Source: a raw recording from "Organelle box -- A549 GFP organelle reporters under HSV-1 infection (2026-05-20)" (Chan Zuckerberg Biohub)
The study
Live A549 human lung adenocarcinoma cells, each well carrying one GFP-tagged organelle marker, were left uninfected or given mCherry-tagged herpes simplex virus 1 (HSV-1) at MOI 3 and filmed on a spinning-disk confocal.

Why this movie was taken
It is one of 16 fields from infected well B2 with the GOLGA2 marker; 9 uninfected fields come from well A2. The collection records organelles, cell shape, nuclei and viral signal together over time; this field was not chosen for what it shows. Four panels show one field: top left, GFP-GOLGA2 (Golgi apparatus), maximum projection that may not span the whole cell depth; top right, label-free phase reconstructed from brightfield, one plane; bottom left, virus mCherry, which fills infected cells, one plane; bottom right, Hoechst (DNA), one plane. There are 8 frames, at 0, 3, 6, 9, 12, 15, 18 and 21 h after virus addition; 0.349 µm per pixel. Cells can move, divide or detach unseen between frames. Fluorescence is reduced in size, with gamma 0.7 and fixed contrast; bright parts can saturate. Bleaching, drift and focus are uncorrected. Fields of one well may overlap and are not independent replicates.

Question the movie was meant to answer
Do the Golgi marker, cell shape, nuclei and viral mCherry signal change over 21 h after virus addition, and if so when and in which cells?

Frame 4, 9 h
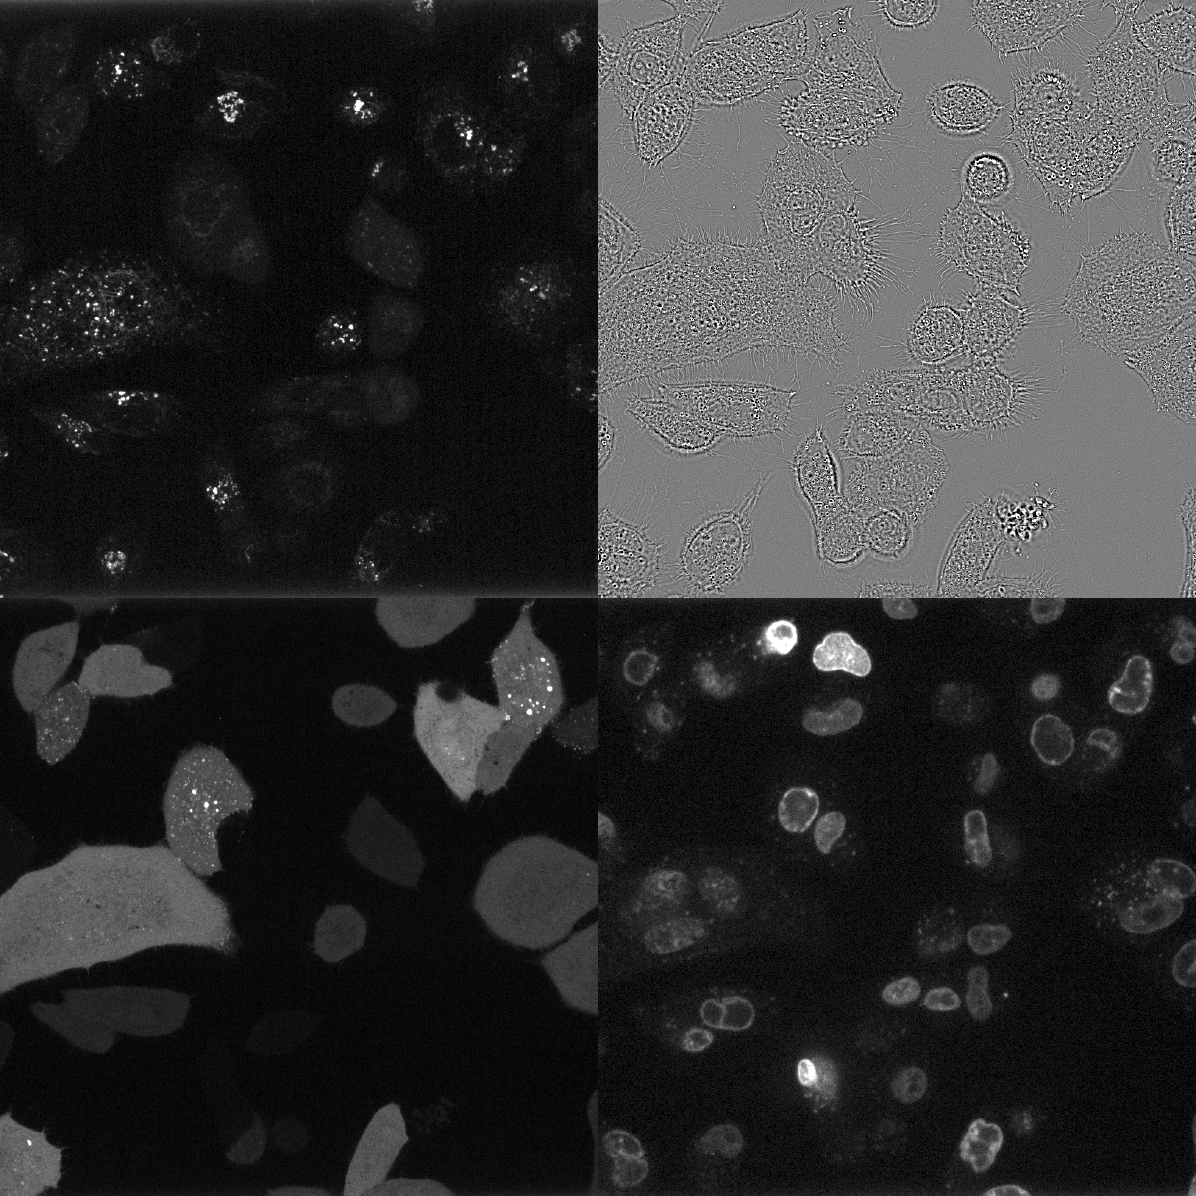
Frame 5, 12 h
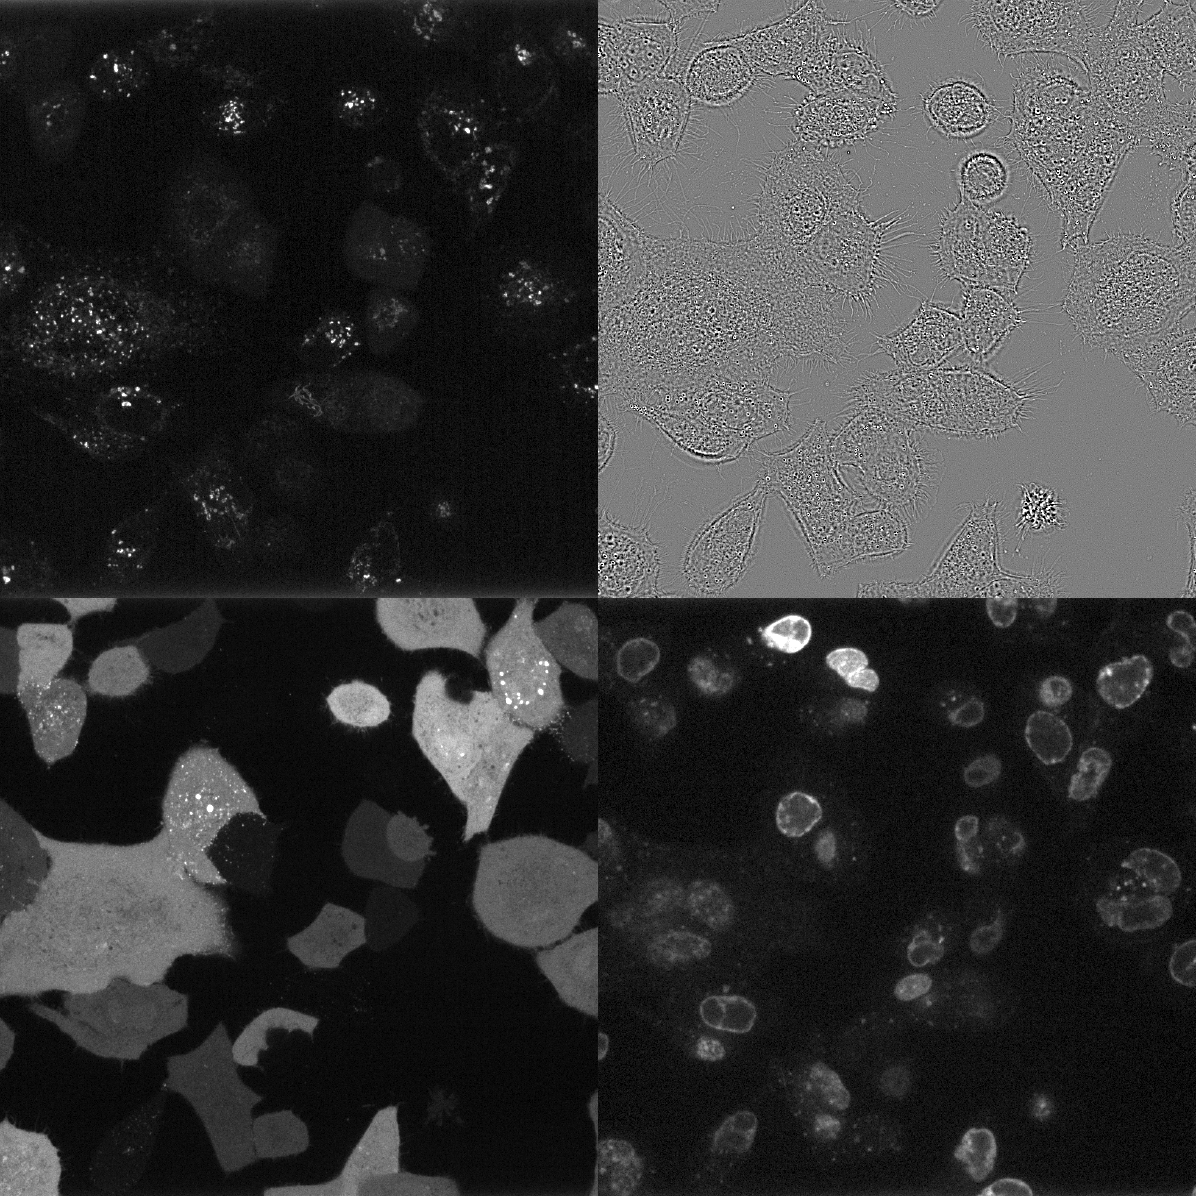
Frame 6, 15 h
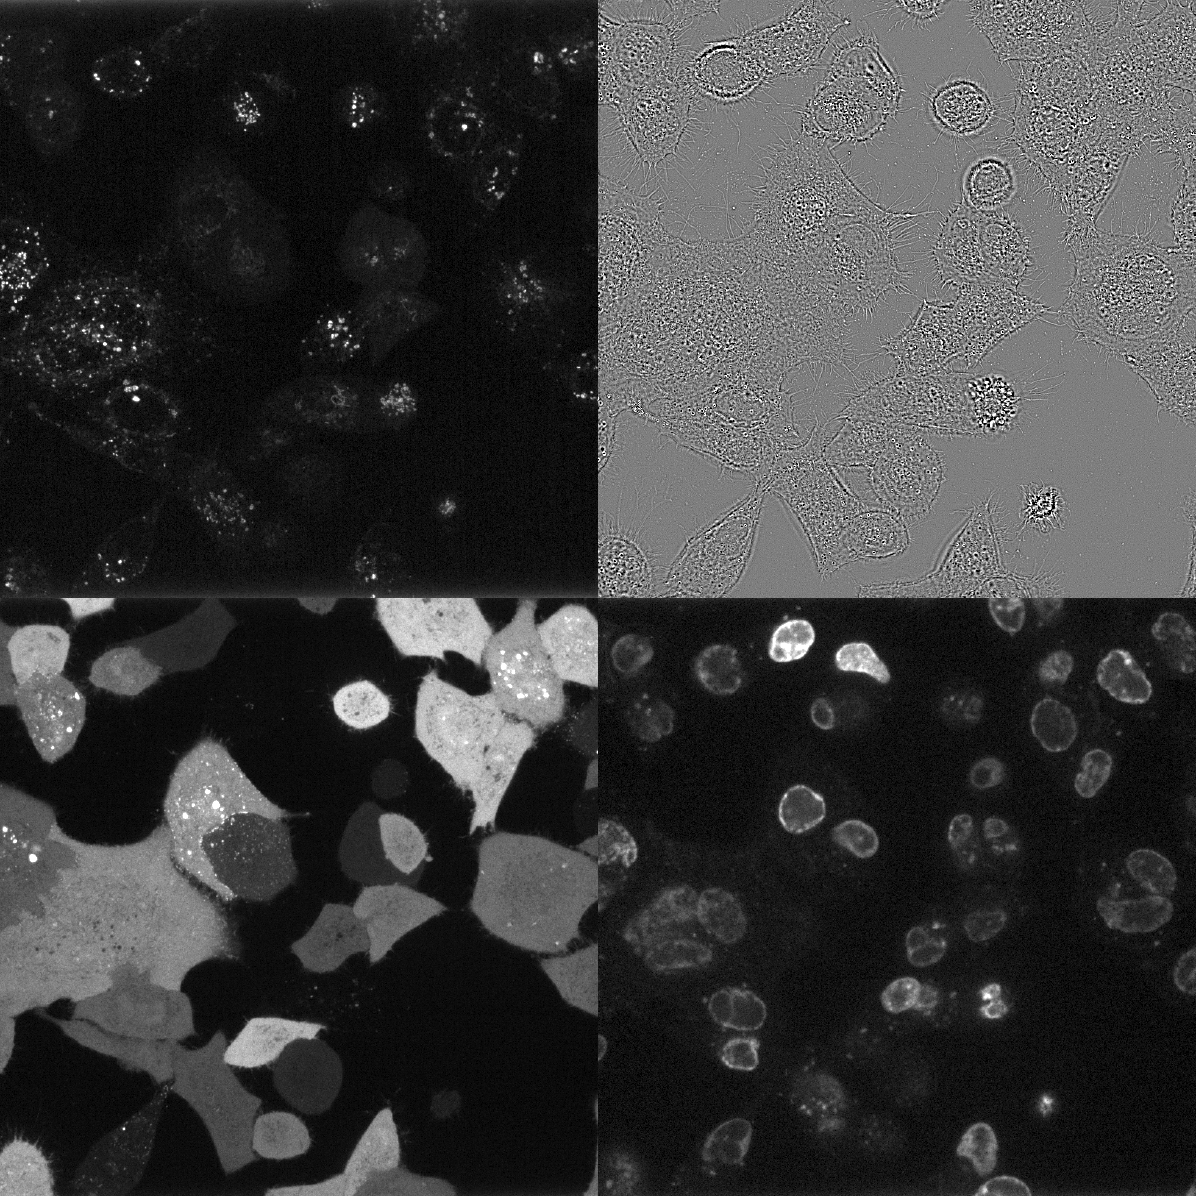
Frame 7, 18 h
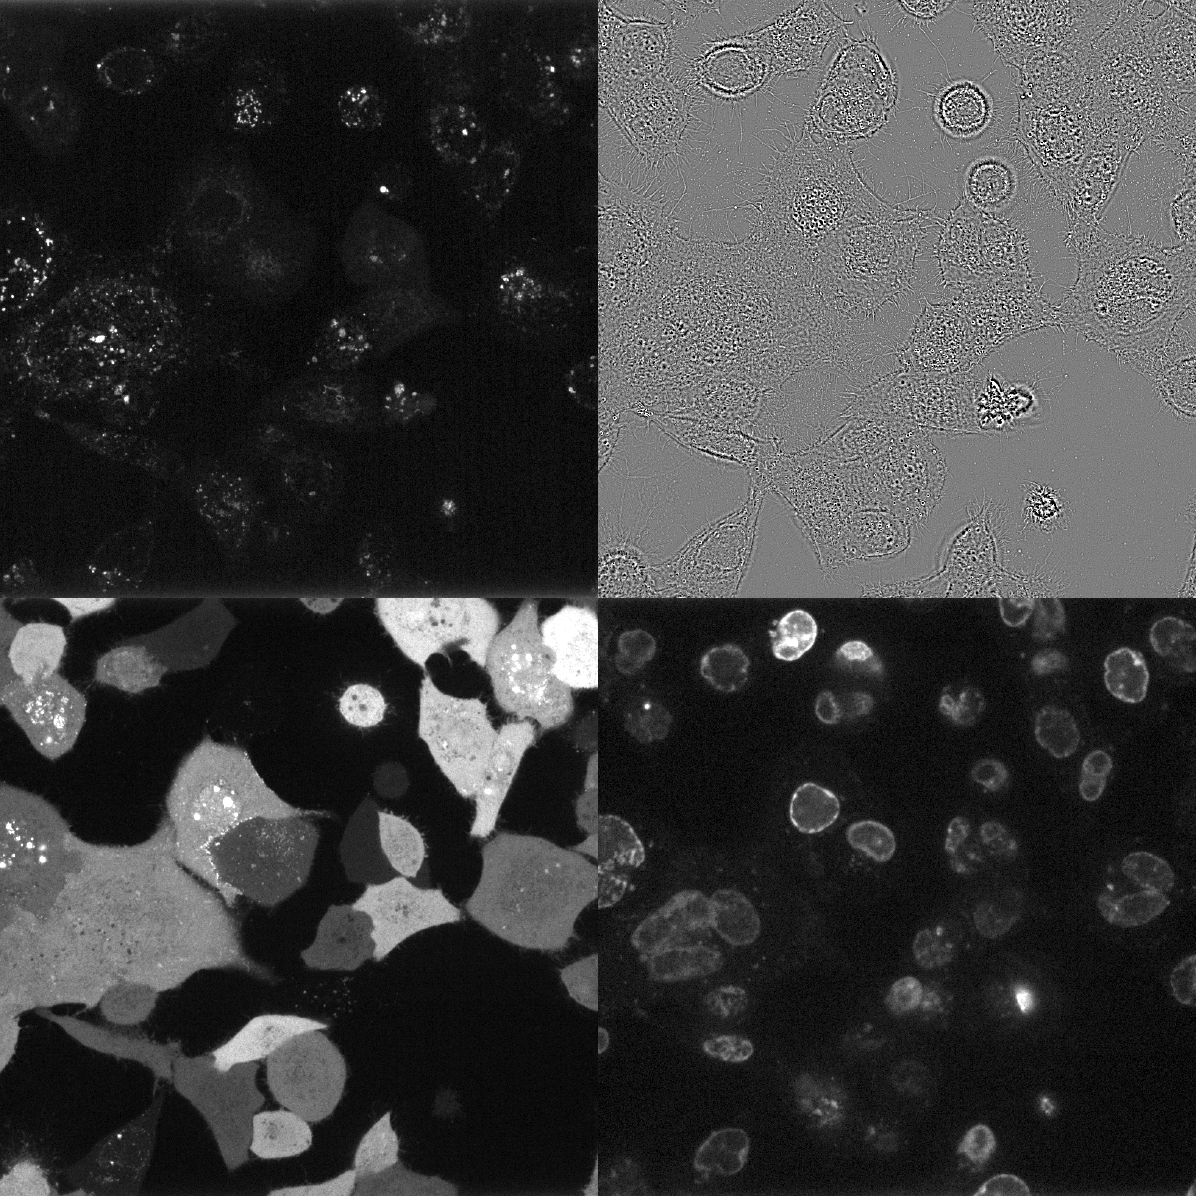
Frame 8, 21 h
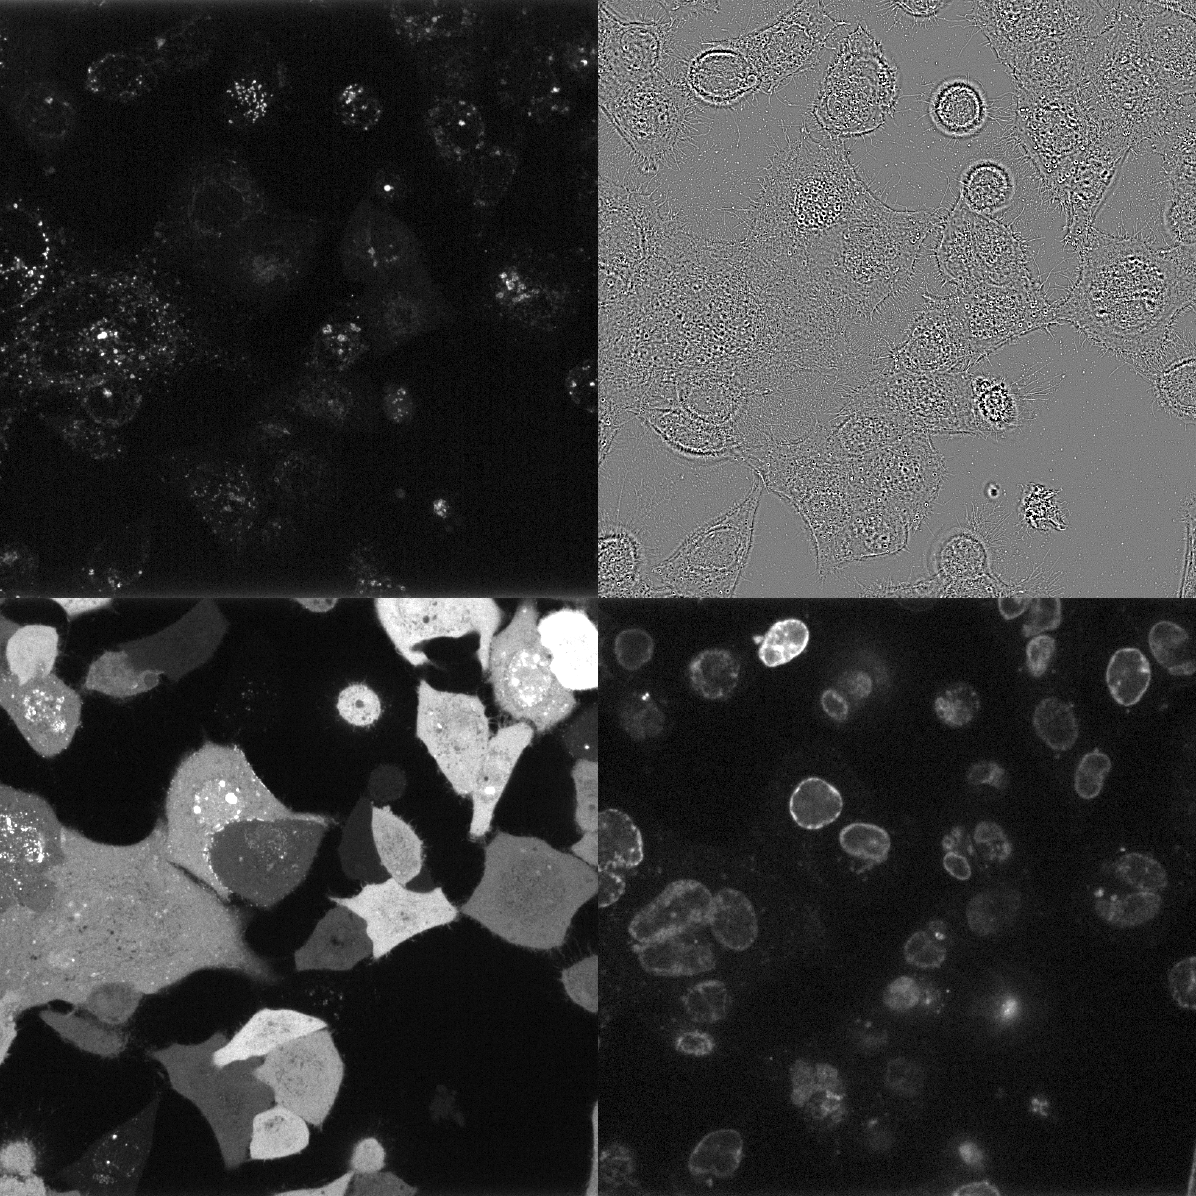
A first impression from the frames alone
MCherry puncta gather along one cell-cell contact with a late-infected neighbour. Seen: puncta begin to mark this border at 12 h, form a row by 15 h and line most of it at 18 h, persisting at 21 h while small cytoplasmic puncta become sparser. Large perinuclear puncta remain. A few puncta also lie on a free edge, so the bias is strong but not exclusive. Known: HSV-1 can direct virions to cell junctions. Inference: this may be polarised delivery of viral material toward a newly infected neighbour. It could also be tagged membrane glycoprotein, endosomes pushed to the margin, or puncta on the neighbour's side.

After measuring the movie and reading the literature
Herpes particles likely line one cell-cell border
In one herpes-infected lung cell, bright viral dots line the border with a late-infected neighbour, most likely virus particles collecting at the cell's edge as already filmed in other cell types, but only 2 of 18 similar cells showed this clearly.

An infected A549 cell first shows faint mCherry specks over its nucleus at 6 h. By 9 h large bright bodies lie within the Hoechst outline and small spots fill the cytoplasm. The first reader called the large bodies perinuclear; nearly all are within the nucleus. A neighbour that was separate at 6 h has pressed into the cell by 9 h, still mCherry-negative.

From 15 h a row of spots marks that contact. Bright border occupies 21%, 31% and 28% of it at 15, 18 and 21 h, against 1-3% of the remaining outline; at 12 h there is no excess. Meanwhile spots away from the border fall from 4.7 to 1.2 per 100 µm2. The same measure is zero at 8 of 8 bright/dim contacts of 6 diffuse cells, so this is not an edge effect.

Several results speak against a strong reading. A clear row occurs in only 2 of 18 punctate cells that touch another cell; 7 are ambiguous and 9 have none, scored by eye. The bias to the contact does not pass a shift test at any time (p 0.07-0.44). A free edge carries a weaker row here, and in the field 12 cell one free edge is about as dense as the contact. Spots in the neighbour are not graded from the contact.

The order nucleus, cytoplasm, then surface is what a capsid-tagged herpesvirus would show (established for nucleus and cytoplasm). I infer that particles gathered at favoured peripheral sites, this contact among them. Untested are the identity of the spots, which cell's membrane bears them, and whether they left the cell. Delivery aimed at the neighbour is not shown. The neighbour later has spots over its own nucleus, which fits spread from this cell or a late start from the inoculum. The mCherry image is one plane, so no projection stacked the spots, though a sloping surface could look like a line.

No paper accompanies the record, which says mCherry fills cells. The nearest paper, PMC10883806, filmed HSV-1 particles accumulating over hours at cell contacts and passing to an uninfected cell, and found gE, gI and US9 unnecessary. The suggested gE-null test would therefore not settle it. PMC11406995 places the cell's own secretory vesicles at such sites even without infection.

What remains is one good example, and a second less selective one, in A549 cells, of a behaviour known elsewhere. Knowing the virus construct and adding a capsid stain would settle what the spots are.

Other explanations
1. Tagged envelope protein, endosomes or other vesicles at the margin, without capsids: ~20%. For: no second marker, few cells do it. Against: intranuclear bodies come first.
2. Spots on the neighbour's membrane or taken up by it: cannot be resolved; ~10% as the sole account; compatible with the best explanation.
3. Optics, folding or thickness of soluble mCherry at a step edge: ~3%. Against: occupancy 0.000 at 8 of 8 diffuse-cell contacts.
4. The row is real but its bias to this contact is chance: not excluded (p 0.07-0.33 at 15-21 h). This concerns location, not identity.
5. The neighbour was infected late by the inoculum, not by this cell: cannot be separated; contact formed between 6 and 9 h and its mCherry appears at 12 h.
Imaging: mCherry is one plane, not a projection or average, so projection did not stack spots into a row; but one plane may cut a sloping, spot-covered surface as a line, and focus changes could alter spot counts between frames. Resizing and gamma do not create rows, as the diffuse contacts show. With 3 h steps, movement of spots is not followed.

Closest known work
PMC10883806 (opened): nearest. Live HSV-1 with mRFP-VP26 and gM-pHluorin: single particles exit at preferred sites and accumulate over hours at the periphery and cell-cell contacts (text and Fig. 10A caption); Fig. 10B caption: transfer to an uninfected cell, with capsid protein in its nucleus about 4 h later. Vero, Panc-1, MRC5 and REF cells; gE, gI and US9 not required, so a gE-null virus would not decide the matter. Same: place and gradual build-up. Differs: here A549, later hours, unknown tag, 3 h steps, cell also filled diffusely. Left as new: only an example in A549, with particle identity unproved.
PMC11406995 (opened): HSV-1 and Rab6 vesicles gather at cell corners, extensions and junctions, Rab6 also without infection.
PMC8704881 (opened): review; gE/gI promote delivery to junctions, citing Johnson 2001 (not opened).
PMC3432071 (opened): tagged VP26 forms nuclear aggregates depending on tag, cell type and stage; matches the nuclear bodies; no border row in the passages read.
PMC3116869 (opened): pseudorabies VP26-mRFP (nuclear, then cytoplasmic puncta) beside a diffuse red reporter; matches the two patterns, but two viruses were mixed deliberately.

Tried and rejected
A first count using a fixed brightness ratio (7/59 µm contact vs 0/71 free at 18 h) favours contacts, because blur into black dims free-edge spots; replaced by residuals along the outline. It also gave only 2/65 µm at the contact at 21 h. Two field 13 controls were discarded for merged masks, and one field 7 mask was wrong; 8 contacts were remeasured. A gradient of spots in the neighbour from the contact: none. A general rule that punctate cells line their contacts: rejected, 2 of 18. gE-null virus as a decisive test: rejected from the literature.

